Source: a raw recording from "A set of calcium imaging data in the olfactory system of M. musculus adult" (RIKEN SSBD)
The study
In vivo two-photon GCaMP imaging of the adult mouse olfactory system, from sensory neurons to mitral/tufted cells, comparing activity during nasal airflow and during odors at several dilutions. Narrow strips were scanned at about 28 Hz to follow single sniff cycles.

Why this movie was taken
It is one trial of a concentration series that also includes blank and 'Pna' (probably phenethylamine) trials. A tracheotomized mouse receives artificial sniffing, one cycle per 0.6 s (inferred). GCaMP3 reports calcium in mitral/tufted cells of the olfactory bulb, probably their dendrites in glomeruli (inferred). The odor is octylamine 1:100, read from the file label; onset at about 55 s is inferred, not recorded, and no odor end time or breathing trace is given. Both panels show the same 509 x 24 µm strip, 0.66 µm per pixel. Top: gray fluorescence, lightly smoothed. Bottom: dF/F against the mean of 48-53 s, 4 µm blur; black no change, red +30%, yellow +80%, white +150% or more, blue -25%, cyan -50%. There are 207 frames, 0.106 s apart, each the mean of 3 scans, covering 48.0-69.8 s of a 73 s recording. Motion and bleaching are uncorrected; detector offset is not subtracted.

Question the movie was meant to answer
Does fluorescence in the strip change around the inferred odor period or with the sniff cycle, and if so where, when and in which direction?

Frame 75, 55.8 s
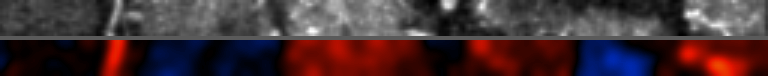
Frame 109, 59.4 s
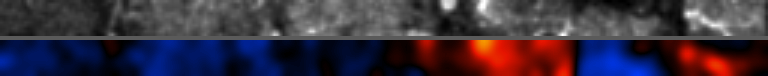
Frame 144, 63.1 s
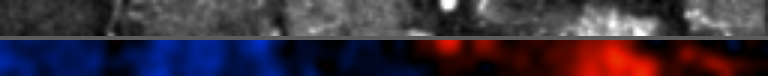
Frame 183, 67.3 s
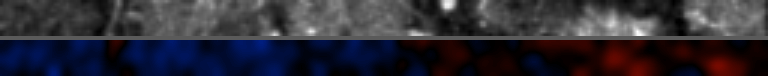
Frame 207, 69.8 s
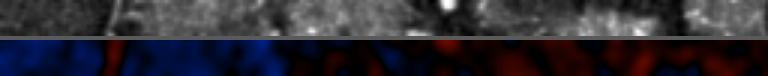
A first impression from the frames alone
One glomerulus switches from sustained suppression to sniff-locked excitation while its excited neighbor is still surging. Seen in frames: calcium in this tuft is below reference from about 55.6 to 61.1 s, with a sharp border against the excited tuft, and its weak sniff rhythm nearly vanishes. It is still low at 61.7 s, raised by 61.9-62.3 s and strongly raised at 63.1 s, then decays over several seconds. Earlier notes measured about -15% switching to +24%. The adjacent tuft peaks in the same 61.9 s frame, so its falling silent did not release this one. Inference: post-inhibitory rebound, restored or off-type sensory drive, or low residual odor exciting a glomerulus that high odor suppressed. The last idea fits a concentration series: as odor washes out, concentration sweeps downward and the sign could flip.

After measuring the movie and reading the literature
Odor silences a glomerulus, which then overshoots
In one mouse, one input module of the smell center that normally pulses with every artificial sniff went almost silent in all four odor trials examined, then resumed at the same point in the sniff cycle and ran brighter than before for about one to five seconds, which did not happen in the one odor-free trial.

The cause is untested: no sensory-input imaging, inhibition block, odor measurement or weak octylamine trial was available, and odor end is inferred. What follows concerns one glomerulus in one mouse.

A glomerulus gathers axons from one type of sensory neuron, and its mitral and tufted dendrites can pulse with airflow alone. The one at x 576-656 does so clearly before odor, contrary to the first reader's 'weak rhythm'. In the octylamine trial its calcium falls over about two sniffs to -18% (dF/F panel), while the rhythm shrinks from 6.3 to 0.8. The end glomerulus goes on pulsing, so air was still moving. After about 61.2 s come one partly recovered sniff and then +21%, decaying with a time constant of 2.7 s.

This is not chance or display. The drop and overshoot occur in 4 of 4 odor trials, two amines included, and 0 of 1 blank; the Pna 1:300 overshoot is weak. Scanned in 48 bins, only this glomerulus does it, and no bin does in the blank. Shift, repeated frames, saturation, blur and drift cannot produce it. The rhythm returns within 3-13° of its earlier phase. It is larger than before in each odor trial, but the blank's ordinary rhythm is as large as the Pna values, so a true gain change is not established.

The bright neighbor is not the likely source of suppression: its response falls from +60% to +5% across trials while the tuft stays at -31 to -24%. Its late surge, which the reader took as continuing excitation, is itself an offset event, seen in 4 of 4 odor trials. That also speaks against pure post-inhibitory rebound, since the neighbor was never suppressed.

Two explanations stay close. Fast recovery at every dilution, with phase kept, favors release from inhibition with overshoot (about 45%). The longer overshoot after Pna 1:100, and mild excitation in the blank, favor residual odor exciting a glomerulus that stronger odor suppresses (about 30%). Against the latter, 1:900 still suppresses almost fully, and the overshoot is not ordered by dilution. A shared off-type drive is third (about 20%). Mitral/tufted calcium cannot say whether suppression begins in the nose or in the bulb.

The nearest paper I opened reports inhibition followed by overshoot in juxtaglomerular neurons (PMC3578271); mitral off-responses (PMC4219419) and concentration-suppressed glomeruli (PMC11908152) are also known. New here is only the whole-glomerulus form with the airflow rhythm lost and regained. The probable source paper, Iwata et al. 2017, could not be opened, and its Fig. 6/S6 may plot these traces. I score it as a repeatable new case of a known kind.

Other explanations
1. Residual low odor excites a glomerulus that higher odor suppresses (sign flip during washout). About 30%. For: the Pna overshoot lasts longest at 1:100; decay takes seconds; the blank, possibly carrying trace odor or a flow step, mildly excites both this tuft (+9% grey, +5% panel) and the neighbor (+12% grey). Against: Pna 1:900 suppresses almost as strongly as 1:100; the overshoot begins at nearly the same time across a ninefold range (zero crossing 61.89, 61.89, 61.57 s); amplitude is not dilution-ordered (+19, +8, +15% grey); no excitation on the first odor sniff in 4 of 4 trials. Not tested: weaker octylamine.

2. Extra off-type drive shared with the neighbor (valve or pressure step, or sensory-neuron OFF response). About 20%. For: the neighbor also peaks at 61.9-62.1 s in 4 of 4 odor trials, even at Pna 1:900 (+5 to +28%). Against: the blank shows no event at 62 s, and mid and end glomeruli do not rise (their small falls are not evidence, since the blank falls too).

3. Release from lateral inhibition by the bright neighbor: <5%. Suppression does not scale with it, and it is at its peak when the tuft rises. Inhibition from glomeruli outside the strip is not excluded and belongs with the main explanation.

4. Motion, focus, bleaching or hemodynamics: <3%. Shift <0.1 real px, sharp glomerular edge, opposite sign in touching glomeruli, recovery within a sniff, 0 of 48 bins in the blank.

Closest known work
NEAREST: PMC3578271 (opened, passages). Two-photon imaging and recording of juxtaglomerular neurons in mouse bulb: some cells give OFF responses, and 4 of 7 odor-inhibited neurons fired above prestimulus level after odor ended. Same: inhibition, then overshoot at offset. What is left as new: seeing it in a whole M/T glomerular tuft, with the airflow rhythm abolished and restored in phase, in 4 of 4 trials of two amines.

PMC4219419 (opened, passages): mitral cells occasionally show off-responses; none in almost 1000 external tufted cell-odor pairs. Same: OFF responses on the M/T side. Differs: somata, no link to an airflow rhythm.

PMC11908152 (opened, passages): M/T glomeruli suppressed more with concentration, or non-monotonic, in awake mice. Same: suppressed glomeruli and concentration-dependent sign change, the basis of the residual-odor rival. Differs: no offset overshoot in the passages read.

PMC8059884 (opened, passages): suppressive M/T calcium responses nearly always accompany reduced glutamate input. Same: suppressed glomeruli; points to an input-side cause. No overshoot in the passages read.

PMC6597857 (opened, passages): artificial inhalation; inhalation-linked suppression is rare in M/T cells.

PMC7378796 (opened, passages): sniff-locked GCaMP signals; cites Iwata 2017.

PMC3610170 (opened, passages): apparent offset responses can come from sniff bursts; here sniffing is artificial and its rate fixed.

PMC7335155 (opened, passages): odor antagonism in sensory neurons; no overshoot in the passages read.

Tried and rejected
- Lateral motion and focus: rejected by shift and texture. An attempted registration in a check crashed and was redone in a check.
- Repeated frames: none; saturation 0.13% of ROI pixels.
- Phase fit at a fixed 1.587 Hz gave drifting phases; the real rate is about 1.667 Hz, so it was refitted.
- Raised rhythm gain after odor: true within each odor trial (1.2-1.8x), but pre-odor rhythm differs between movies by as much (6 versus 9.6 in the blank), so I do not claim a gain change as established.
- Suppression tracking the neighbor within odor: slow correlations 0.94, -0.31, -0.62, 0.43, no consistent sign.
- Ordered dose-response of overshoot amplitude: not found.
- End and mid glomerulus falling at offset as a control: dropped, because the blank falls as well.
- The bright spot's +28% step in the main movie does not repeat in the other odor trials and a similar rise occurs in the blank at another time.
- Projection or excerpting: each frame is a mean of 3 scans (0.106 s), which slightly lowers a 0.6 s rhythm equally in every epoch; the 4 µm blur softens but cannot move an edge by a glomerulus; fixed F0 (48-53 s) with uncorrected drift can bias late values by a few percent (blank -4% by 67-70 s) but not produce an 18% drop and reversal in two sniffs. The grey panel shows the same change without dF/F.

